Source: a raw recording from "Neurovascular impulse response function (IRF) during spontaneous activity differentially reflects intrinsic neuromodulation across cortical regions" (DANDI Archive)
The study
The authors use widefield imaging of dorsal cortex in awake, head-fixed mice to ask whether the coupling between spontaneous neuronal activity and haemodynamics depends on neuromodulators. Pupil, whisking and body movement track arousal.

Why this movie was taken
It is one of many resting-state recordings, not chosen for its content; no stimulus or drug is noted. Female Thy1-jRGECO1a mouse with EEG electrodes; windows over both hemispheres, anterior up (possibly rotated or mirrored). Left: population neuronal calcium (jRGECO1a). Middle: norepinephrine (GRAB-NE). Right: total haemoglobin (blood volume). All show the same field as change from each pixel's clip median; brighter is more. Ranges: calcium -10.4 to +9.0% dF/F, GRAB -9.3 to +4.0% dF/F, haemoglobin -2.0 to +3.3 µM. The excerpt lasts 54 s (181 frames, 0.3 s apart); alternate middle and right frames are interpolated. Fluorescence is haemoglobin-corrected, but vessel artefacts can remain; motion and bleaching are uncorrected. Single cells are not resolved; no spatial scale. Recorded behaviour: pupil about 23% of eye diameter at first, widening from about 8 s to 60-65% at 22-48 s, then 45% at the end; whisking and movement are higher from about 12 s.

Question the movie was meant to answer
How do calcium, norepinephrine and blood volume vary over the cortex, and in relation to one another, as arousal changes?

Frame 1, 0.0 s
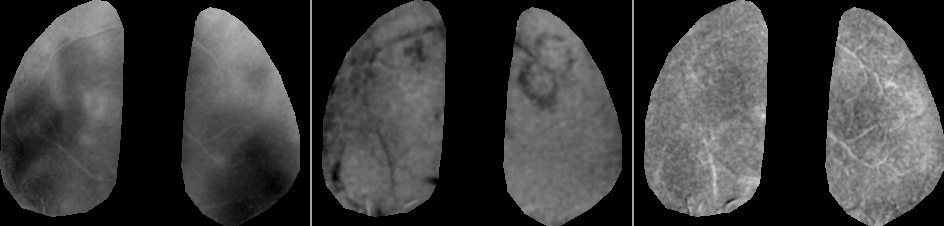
Excitatory neurons, noradrenergic axons and blood vessels share this dorsal cortex. Thy1-jRGECO1a reports pooled calcium, mainly from pyramidal cells and their processes. GRAB-NE reports extracellular norepinephrine, which in cortex comes from widely branching locus coeruleus axons. Total haemoglobin reports blood volume, set largely by how dilated the arterioles are. From other work, local activity dilates vessels within about a second or two, whereas norepinephrine can constrict them through adrenergic receptors, so arousal may change how blood volume follows neuronal activity. The recording tests this across a spontaneous rise in arousal.

The mouse starts in a low-arousal state, with a pupil of only about 23% of eye diameter. Norepinephrine fits this, since GRAB-NE lies below its clip median over most of both hemispheres and fairly evenly, as expected of a diffuse projection; the dark lines and frontal rings probably reflect vessels or uneven sensor signal. Neuronal activity is regional instead: calcium is well below median in posterolateral cortex on both sides and higher frontally, perhaps one phase of a slow, bilateral cortical wave. Blood volume is near or modestly above median and does not copy the calcium map; branching surface vessels stand out in one hemisphere, suggesting they hold more blood than their clip median.

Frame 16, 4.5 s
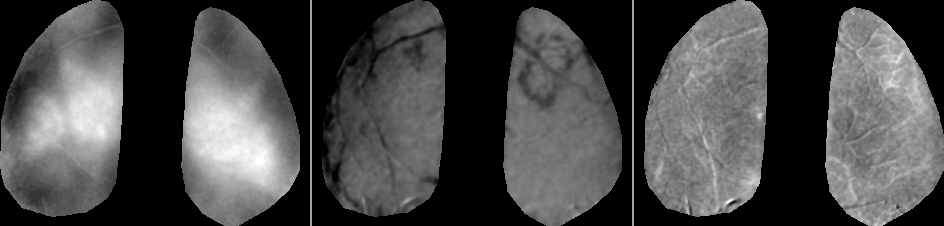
Excitatory neurons in this low-arousal cortex are cycling through large shared up and down swings, which supports the earlier idea of a slow bilateral wave. Calcium falls over most of both hemispheres by 1.5 s and returns as paired patches by 2.4 s. Activity fills medial and posterior cortex at 3.0 s, switches to the lateral margins at 3.6 s, and surges again medially at 4.2-4.5 s while frontal and anterolateral cortex stay low. The mirror symmetry suggests callosal and thalamocortical networks recruited together, as in drowsy or NREM-like states. Calcium is sampled only every 0.3 s, however, so faster delta-band waves would appear as spuriously slow alternation.

Blood volume changes more slowly: it dips in medial and posterior cortex around 0.6-1.5 s, then recovers and evens out, with no match yet to the latest surge, probably because vessels lag neurons. GRAB-NE rises slightly posteriorly during that dip, then dims. This could be a small norepinephrine fluctuation that constricts vessels, but the opposite signs also fit imperfect haemoglobin correction. No arousal-related norepinephrine rise is evident yet.

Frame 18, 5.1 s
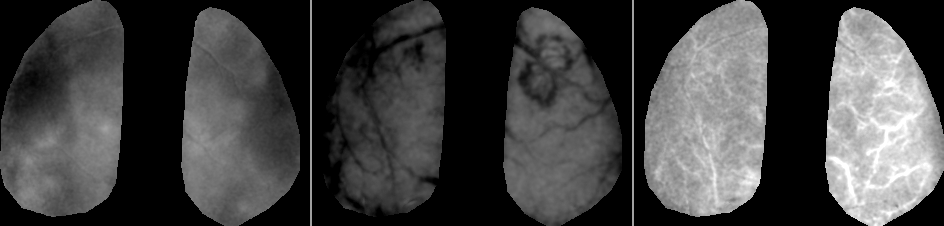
The excitatory population is leaving its medial surge for a quieter phase. Calcium spreads back into posterior cortex of both hemispheres by 4.8 s as anterolateral cortex stays low, then drops by about 6% in medial cortex within 0.3 s, leaving only modest posteromedial activity at 5.1 s. A near-synchronous decline suggests that a shared up state is ending, probably as recurrent excitation fails, rather than a wave moving on.

Blood volume now rises broadly in both hemispheres, most strongly in branching surface vessels of one of them. These are probably pial arterioles dilating after the preceding bilateral surges, as lagged neurovascular coupling predicts. The stronger filling on one side is not explained by the symmetric calcium alone and may reflect vessel anatomy.

GRAB-NE dims as vessel-shaped shadows deepen. Falling norepinephrine could relax vessels, but those shadows favour residual haemoglobin absorption for at least part of the dimming. No arousal-related norepinephrine rise has begun.

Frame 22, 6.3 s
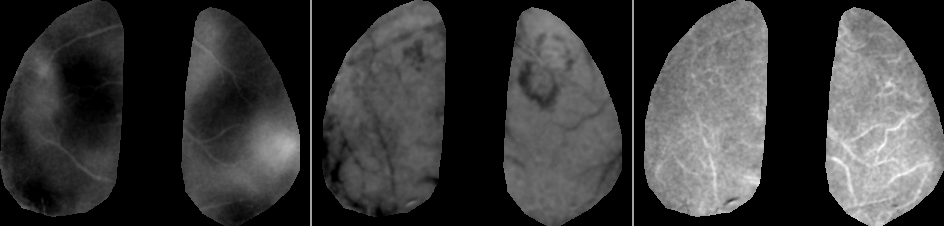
Excitatory neurons are still in the low-arousal cycle: the medial up state has ended and activity has moved to the lateral margins. Calcium shrinks to scattered patches by 5.7 s. Lateral populations then fire on both sides at 6.0 s, and medial cortex falls silent by 6.3 s. This time the hemispheres are not mirrored: one lateral focus fades and spreads medially while the other, farther posterior, strengthens. Probably local thalamocortical or recurrent circuits trigger these bursts, with weaker callosal locking. Vessel-shaped lines in the calcium map are residual absorption, not neuronal activity.

Blood volume peaks at 5.4 s in both hemispheres, at about 1.9 µM above median on one side and at least 2.8 µM in the vessel-rich one, then begins to fall by 6.0 s. The peak comes about a second after the 4.2-4.8 s medial surge with no increase in body movement, so lagged neurovascular dilation is the simplest reading.

GRAB-NE is dimmest at 5.4 s and recovers as its vessel shadows fade, favouring haemoglobin contamination. However, its shadows are strongest opposite the larger blood-volume surge, so correction error alone may not explain them.

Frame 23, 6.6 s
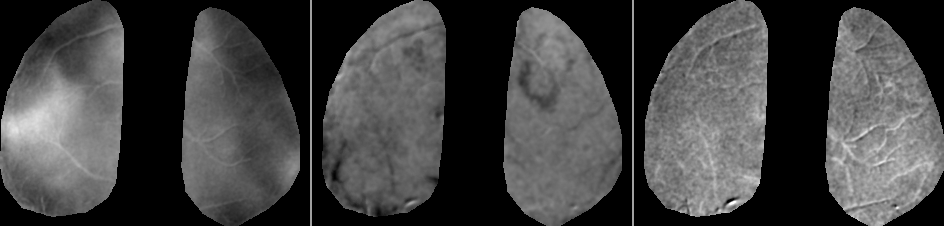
Excitatory neurons in lateral cortex now burst in the hemisphere that was quieter. Calcium there climbs from near its low to a strong lateral focus within 0.3 s, with a weaker rise reaching the midline, while the opposite lateral focus collapses to a remnant at its edge. Since the new focus lies near the mirror position of the old one, the asymmetry noted at 6.3 s may partly be a delay between hemispheres. Callosal conduction takes only tens of milliseconds in other work, so a lag this long probably reflects slow recruitment of local recurrent circuits or separate thalamic drive. Medial silence was brief: calcium has partly recovered there on both sides, consistent with another down-to-up transition.

Blood volume falls, mainly in the hemisphere with prominent vessels. It shows no increase at the new focus, as expected this early, and paired light-dark vessel edges suggest slight motion. GRAB-NE brightens slightly as several vessel shadows fade, which is still weak evidence for norepinephrine release.

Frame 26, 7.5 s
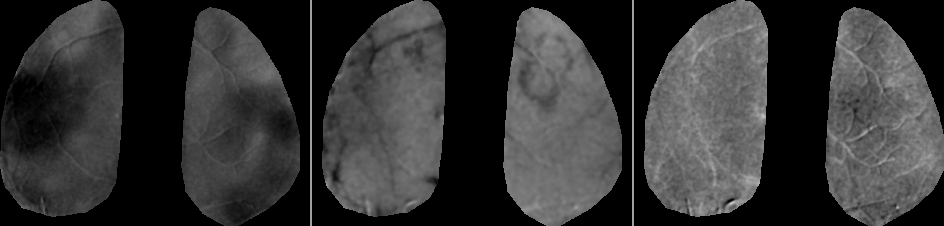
Excitatory neurons in lateral cortex stop firing together after their burst, and activity hops forward before most of the cortex quiets. The strong lateral focus becomes one of the lowest-calcium regions by 6.9 s while frontal cortex brightens on both sides. By 7.2 s compact, mirror-placed anterolateral foci and weaker medial patches are active in both hemispheres. The paired foci show that the looser hemispheric locking noted at 6.3 s was temporary; callosal links or shared thalamic drive could align them. By 7.5 s they fade and calcium falls widely, deepest laterally, probably a down state in which recurrent excitation has failed.

Blood volume declines to about 7.2 s, mainly medially in the vessel-rich hemisphere, then partly returns along surface vessels. No local increase follows the lateral burst within 0.9 s, so any dilation is delayed or too weak to see. GRAB-NE shows no sustained rise, and its darkening vessel lines at 7.5 s again suggest residual absorption.

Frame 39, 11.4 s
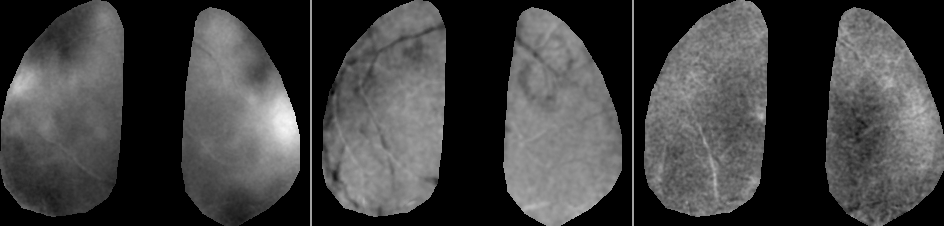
The mouse is probably starting to leave its low-arousal state, while its excitatory neurons still cycle between bursts and silence. One lateral focus fires in the vessel-rich hemisphere at 8.1 s. By 9.6 s both lateral cortices are active, the opposite one as a long oblique band. Calcium then collapses by 10.8 s, deepest frontally on both sides, and paired lateral foci return at 11.4 s, so recurrent bursting persists.

Blood volume now becomes regional. It rises anterolaterally in the vessel-rich hemisphere by 8.7 s and laterally by 10.8 s, with a weaker lateral rise opposite, while medial cortex falls. This follows the lateral bursts by about 1-2 s, supporting delayed neurovascular coupling; the 0.9 s window judged at 7.5 s was too short.

GRAB-NE brightens by 1-2% across both hemispheres, clearest at 11.4 s. As the pupil began widening around 8 s, this may be early locus coeruleus release, and brightening where blood volume both rose and fell argues against haemoglobin error alone. Posterior GRAB-NE, however, only regains about the level it reached at 0.6-1.8 s, so it may still be an ordinary fluctuation.

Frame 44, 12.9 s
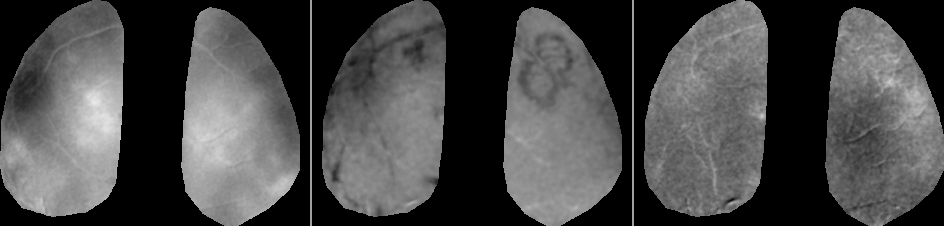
Excitatory neurons switch from lateral bursts to a bilateral medial surge as the mouse begins to move. The paired lateral foci collapse by 11.7 s and those territories become the lowest-calcium regions by 12.0-12.3 s, apart from a brief lateral remnant in one hemisphere. Medial calcium then climbs from 12.6 s on both sides and is strong by 12.9 s, while lateral cortex stays low. Because whisking and movement increase from about 12 s, this may be motor or limb-related drive; but the medial surge at 4.5 s looked similar without it, so another turn of the slow cycle is equally possible.

Blood volume stays raised laterally after the 11.4 s burst and rises frontally in the opposite hemisphere, as lagged dilation predicts. The sharp paired vessel edges at 12.6 s probably mark brain motion.

GRAB-NE falls back by about 1% across both hemispheres at 12.0 s, most frontally where blood volume rose, suggesting residual absorption. Most of the tentative early norepinephrine rise is thereby lost, so sustained release has not yet begun.

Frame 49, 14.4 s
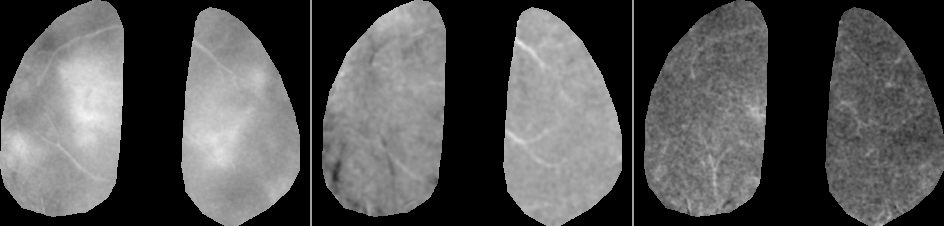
The mouse is now moving into arousal, and excitatory neurons across the whole dorsal cortex shift to a higher calcium level instead of cycling back to silence. Mean calcium, about 4% below median during the low-arousal swings, is about 2% above it from 13.2 s. The rise is largest medially, spreading forward in one hemisphere and peaking posteromedially in the other by 13.8-14.1 s, but the formerly silent lateral territories climb above median too. A field-wide shift that persists shifts the balance from the "equally possible" slow cycle toward arousal- and movement-related depolarising drive.

GRAB-NE brightens across both hemispheres, most between 13.8 and 14.4 s, as the frontal rings fade. This is the clearest sign yet of widespread locus coeruleus release. It crosses the midpoint of its climb at about 14 s, roughly a second after calcium, so norepinephrine as reported here does not lead the cortical activation, although sensor delay could hide an earlier start.

Blood volume first recovers medially where it had been lowest, then falls broadly by 14.4 s despite high calcium. Norepinephrine-driven constriction could oppose neurovascular dilation, but the fall is fast and near-uniform, so a pressure change or motion is also possible. GRAB-NE vessels turning bright suggest that reduced absorption inflates part of its rise.

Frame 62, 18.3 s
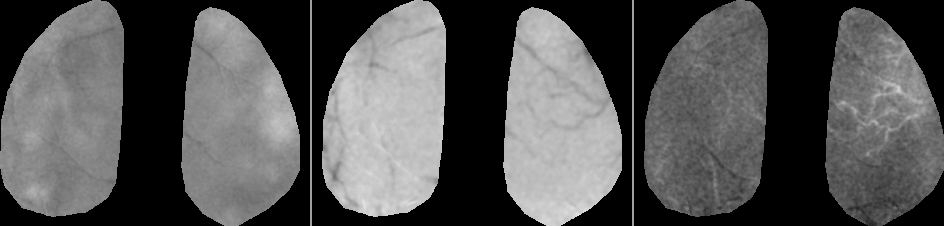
The mouse's arousal system has now lifted cortical norepinephrine to a plateau. GRAB-NE gains most of its rise, about 4%, by 15.6 s, dips slightly at 16.2 s, and is almost uniformly high across both hemispheres by 18.3 s, with little net change in the vessel-rich one after 15.6 s. It stays high even around the filling vessels, where blood absorption should dim it, so locus coeruleus release is now better supported; the dark vessel lines remain residual absorption.

Excitatory neurons do not simply hold the medial active state noted at 14.4 s. Calcium eases a little by 15.6 s, surges medially on both sides at 16.2-16.8 s with frontal cortex joining, then concentrates in central and frontal cortex of the vessel-rich hemisphere at 17.1 s. Motor-related drive is likely, since whisking and movement are raised. By 18.3 s medial cortex is quiet and lateral foci remain.

Branching surface vessels, probably pial arterioles, fill beside that surge from about 17.4 s, consistent with lagged neurovascular dilation. Blood volume falls posteriorly and in the opposite hemisphere despite its own medial surge; norepinephrine may be constricting vessels where local drive is weaker.

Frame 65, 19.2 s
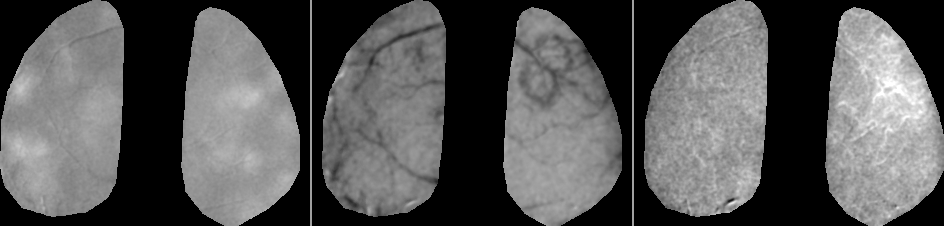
Blood volume is now rising throughout dorsal cortex. It is greatest frontolaterally in the vessel-rich hemisphere, where the increase spreads from pial branches into the tissue between them by 19.2 s. This follows that region's 17.1 s calcium surge by about 2 s, as local neurovascular coupling predicts. The simultaneous rise posteriorly and opposite suggests an added global drive, perhaps movement-related blood pressure or autonomic change, so any constriction there was brief.

GRAB-NE falls by 3-4% after 18.6 s, losing most of its recent rise within 0.6 s as vessel shadows and frontal rings return. A drop that abrupt, coinciding with a blood-volume rise of more than 1 µM, favours blood absorption or motion over norepinephrine clearance alone. The 18.3 s peak, in low-volume cortex, was therefore probably inflated too. Yet GRAB-NE dims more opposite the strongest blood rise, so absorption is not the whole explanation.

Excitatory neurons keep reorganising: lateral foci shift until 18.9 s, then roughly paired central and posterior patches form, with extra lateral foci opposite. Sharp vessel edges at 18.9 s suggest motion.

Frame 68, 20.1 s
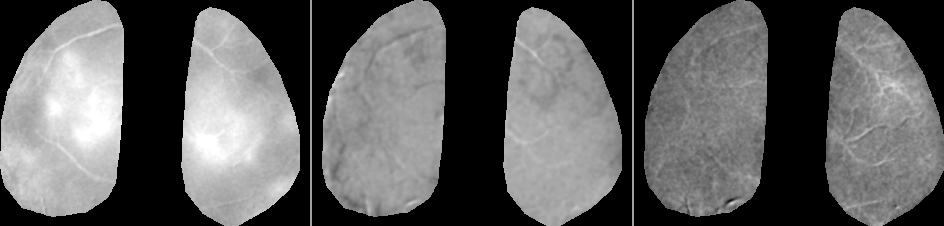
Excitatory neurons switch again from lateral bursts to a bilateral medial surge, about as strong as the one at 16.2-16.8 s. The lateral foci fade by 19.5 s and leave a low-calcium strip, while medial calcium climbs steeply on both sides from 19.8 s. By 20.1 s it spreads toward central and frontal cortex in one hemisphere, and calcium rises almost everywhere else too. Thalamocortical drive linked to movement or arousal probably recruits both sides together.

Blood volume drops across the tissue by 20.1 s while pial branches in the vessel-rich hemisphere stay filled. Local dilation there apparently persists, whereas the added global rise noted at 19.2 s was brief, favouring a pressure or autonomic swing. Dilation from the new surge would not be expected yet.

GRAB-NE rises again and its frontal rings fade. Renewed norepinephrine release is plausible and could constrict vessels, but vessels turn from dark to bright in both the GRAB-NE and calcium maps, so imperfect haemoglobin correction probably inflates both rises.

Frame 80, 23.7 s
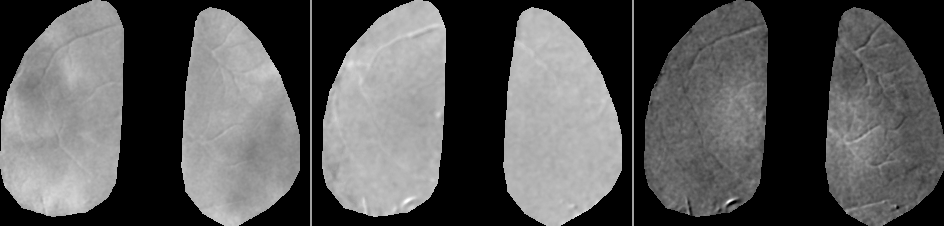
The cortex is now in high arousal, and its vessels follow the excitatory neurons with the clearest spatial match so far. Medial calcium eases slightly by 20.7 s, peaks again on both sides at 21.6 s and spreads across one hemisphere at 21.9 s. It then fades to a moderate, fairly even level by 23.1 s, with relatively low lateral patches by 23.7 s, all still well above the low-arousal level.

Blood volume begins rising over the same paired medial territories at about 21.0-21.6 s, peaks near 22.8 s at about 1.2 µM on both sides and partly persists at 23.7 s. The peak lags the 21.6 s surge by about 1.2 s, which supports local neurovascular dilation. The frontolateral filling in the vessel-rich hemisphere has meanwhile faded.

GRAB-NE climbs, dips at 22.2 s as blood volume is raised, then becomes high and nearly uniform by 23.7 s. The dip is probably partly absorption, but the sustained level fits continuing locus coeruleus release with the pupil now wide. Norepinephrine may be constricting vessels outside the active medial cortex, where blood volume is lowest, although falling absorption could also inflate GRAB-NE there.

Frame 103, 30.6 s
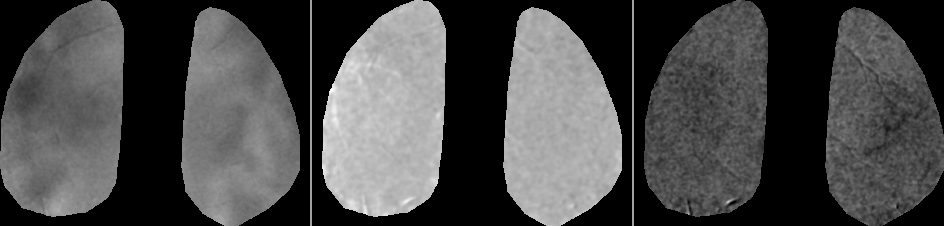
The cortex settles into a sustained high-norepinephrine state in which excitatory activity is flatter and smaller between surges. Regional calcium differences are less than half those of the low-arousal period, yet matching regions of the two hemispheres still rise and fall together. Calcium drops briefly across the field at 25.5 s, deepest laterally on both sides, then recovers by 27.0 s. Paired medial foci are strong by 28.2 s, then give way to scattered patches at 29.4 s and a broad low by 30.6 s. Arousal therefore flattens activity without abolishing bilateral surges, which movement or thalamocortical drive may trigger.

GRAB-NE remains high and nearly uniform throughout, as continuing locus coeruleus release predicts with the pupil still wide; its sample-to-sample wobble of 1-2% is too brief to read as changing release.

The medial blood-volume rise fades by 24.9-26.1 s. Only a modest medial and posterior increase accompanies the 28.2 s surge, weakening by 29.4 s. By 30.6 s blood volume is low across both hemispheres. Noradrenergic constriction may lower it and blunt dilation, but calcium has also fallen and the surge was smaller than earlier ones, so weaker neuronal drive is an equally good explanation.

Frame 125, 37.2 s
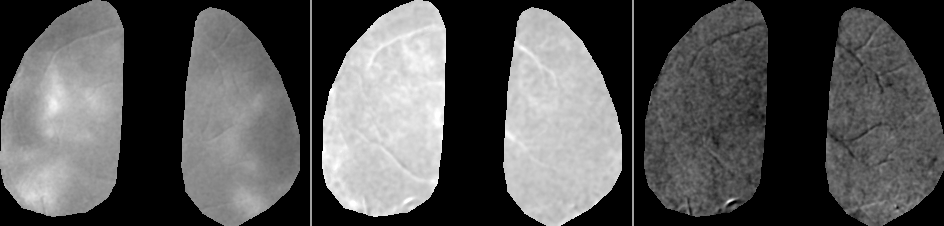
Excitatory neurons in this high-norepinephrine cortex now fire in small, mostly lopsided patches rather than paired medial surges. In the hemisphere opposite the vessel-rich one, calcium rises posteriorly by 31.8 s, along the lateral margin at 32.7 s and in anterolateral and posterolateral foci at 33.9 s. Posterior cortex joins on both sides at 34.2 s. Activity quiets by 36.0 s, then returns centrally and posteriorly at 37.2 s; the partner hemisphere shows only weaker foci. Lateralised sensory or motor input, perhaps from whisking, may drive these patches.

GRAB-NE stays high, wobbling by 1-2% with no further trend, as expected of continued locus coeruleus release with a wide pupil. Surface vessels turn bright in GRAB-NE at 37.2 s, so reduced absorption probably inflates its latest upswing.

Blood volume stays low, with only brief posterior recoveries around 33.0-34.8 s near the posterior firing. Darkened pial branches fit noradrenergic constriction, but the calcium bursts are small, so little dilation would be expected even without it; sharp vessel edges at 36.0 s suggest motion. The 37.2 s activity is too recent to judge its vascular response.

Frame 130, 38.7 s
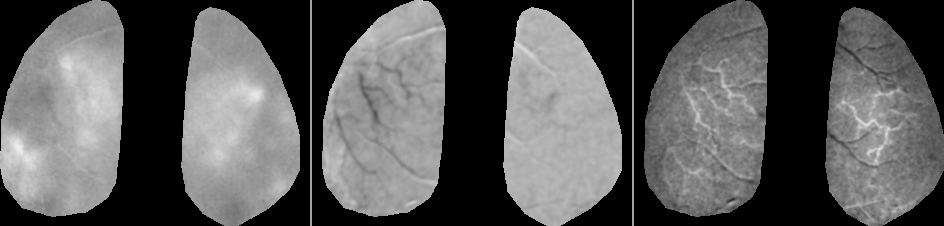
Excitatory neurons recruit both hemispheres into the strongest medial surge so far, and surface vessels quickly follow. Calcium first intensifies in the central focus opposite the vessel-rich hemisphere, then jumps medially on both sides to 7-8% above median at 37.8 s. It is still high at 38.1 s and about halved by 38.4 s, leaving moderate medial activity and lateral foci at 38.7 s. Bilateral recruitment was therefore always available during arousal. Body movement is climbing to its highest of the clip, so movement or shared thalamic drive may trigger the surge.

Branching vessels, probably pial arterioles, fill in both hemispheres by 38.4 s and brighten through 38.7 s, while smoother trunks, probably veins, stay dark. Such selective filling within about a second of the surge favours arteriolar dilation over motion or a uniform pressure change. High norepinephrine evidently does not prevent it. In other mice, locomotion lowers blood volume in large draining veins before cortical vessels fill (PMC11931294), which could help keep the trunks dark.

GRAB-NE falls as dark branches appear where arterioles fill, so absorption probably causes much of the drop. Shadows are far weaker in the vessel-rich hemisphere despite its brighter arterioles, so correction error differs between sides, and a true norepinephrine decline cannot be established.

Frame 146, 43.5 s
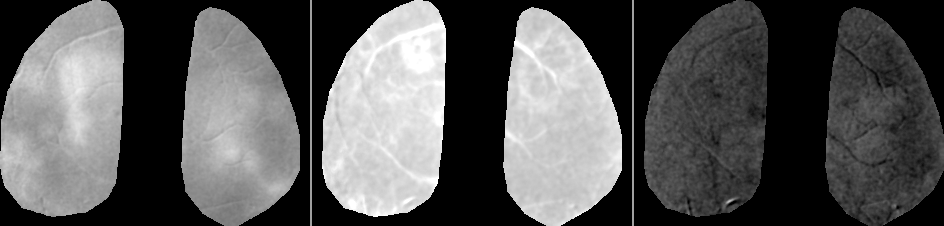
Local neurovascular coupling briefly wins out, then vessels lose blood everywhere. Excitatory neurons surge again medially on both sides, most strongly in the vessel-rich hemisphere at 40.2 s, and subside by 41.1 s. The probable arterioles opposite fade by 42.0 s. In the vessel-rich hemisphere they stay filled through 41.1 s, and the increase spreads into central tissue by 42.0 s before weakening. Longer filling where calcium was higher supports activity-driven dilation, probably passing from pial arterioles into parenchymal vessels, even in high arousal.

Blood volume then falls sharply across both hemispheres by 43.5 s, while calcium rises in a medial strip opposite and a posterior patch in the vessel-rich hemisphere. GRAB-NE, almost even at 42.6 s, jumps to a widespread high. A locus coeruleus burst constricting vessels is plausible, perhaps with movement. However, bright vessels show that reduced absorption inflates the jump, and the frontal hotspot sits where rings appeared earlier, so it may reflect uneven sensor signal rather than local release.

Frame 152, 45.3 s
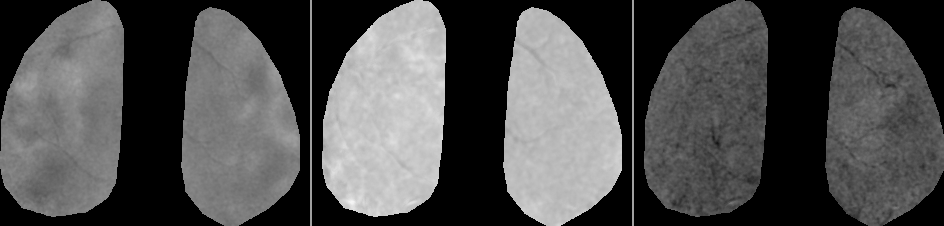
Excitatory neurons in this still highly aroused cortex go from broad medial activity to brief, mostly lateral firing. The medial calcium strip opposite the vessel-rich hemisphere collapses by 43.8 s, when roughly mirrored anterolateral foci appear. These give way to a central patch on that side at 44.1 s, then an oblique anterolateral-to-central band at 44.4 s, while a lateral focus lights in the vessel-rich hemisphere. Most activity is gone by 44.7 s, and only weak lateral patches follow. Such rapid turnover fits short whisker or limb-related inputs, though this is a guess.

GRAB-NE holds its peak until about 44.4 s, then eases by 45.3 s to a more even but still high level. With the pupil still wide, this is probably the end of a transient rather than of arousal. The frontal hotspot and bright vessels fade together, strengthening the case for a signal artefact.

Blood volume recovers only slightly, mainly centrally in the vessel-rich hemisphere, whose pial branches remain dark. Persistent constriction is plausible, but GRAB-NE vessels darken without matching refilling, so total-haemoglobin absorption alone does not explain them.

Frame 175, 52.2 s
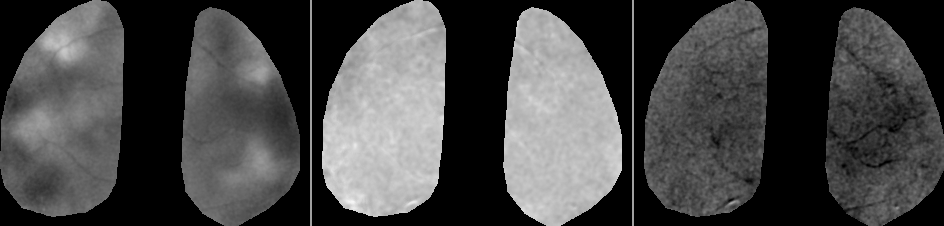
Excitatory neurons are drifting back toward regional swings, smaller than those of the low-arousal start, probably because arousal is beginning to wane. Calcium sinks broadly at 46.8 s, then mirrored lateral populations fire strongly at 47.7 s. They collapse by 48.0 s, fire again as smaller foci at 48.6 s, and even out by 49.8 s. An anterolateral burst appears only opposite the vessel-rich hemisphere at 51.0 s. By 52.2 s, roughly paired anterolateral and more posterior foci flank deeply quiet cortex, recalling the early low-arousal cycling. The pupil's narrowing, to 45% by the end, fits this, although such patterns also occurred during arousal.

GRAB-NE brightens to about 46.8 s as blood volume reaches a low, but bright vessels and paired vessel edges suggest motion or reduced absorption. It then settles slightly lower while remaining high, so norepinephrine may be clearing more slowly than neuronal patterning changes.

Blood volume recovers briefly across both hemispheres at 47.4 and 50.4 s, then falls again by 51.0 s, most in the vessel-rich hemisphere, where branches stay dark. The 51.0 s burst is followed by a local rise of about 0.3 µM relative to the surrounding cortex by 51.6 s, whereas little followed at 47.7 s. Coupling therefore persists, though lingering noradrenergic constriction may hold the overall level down.

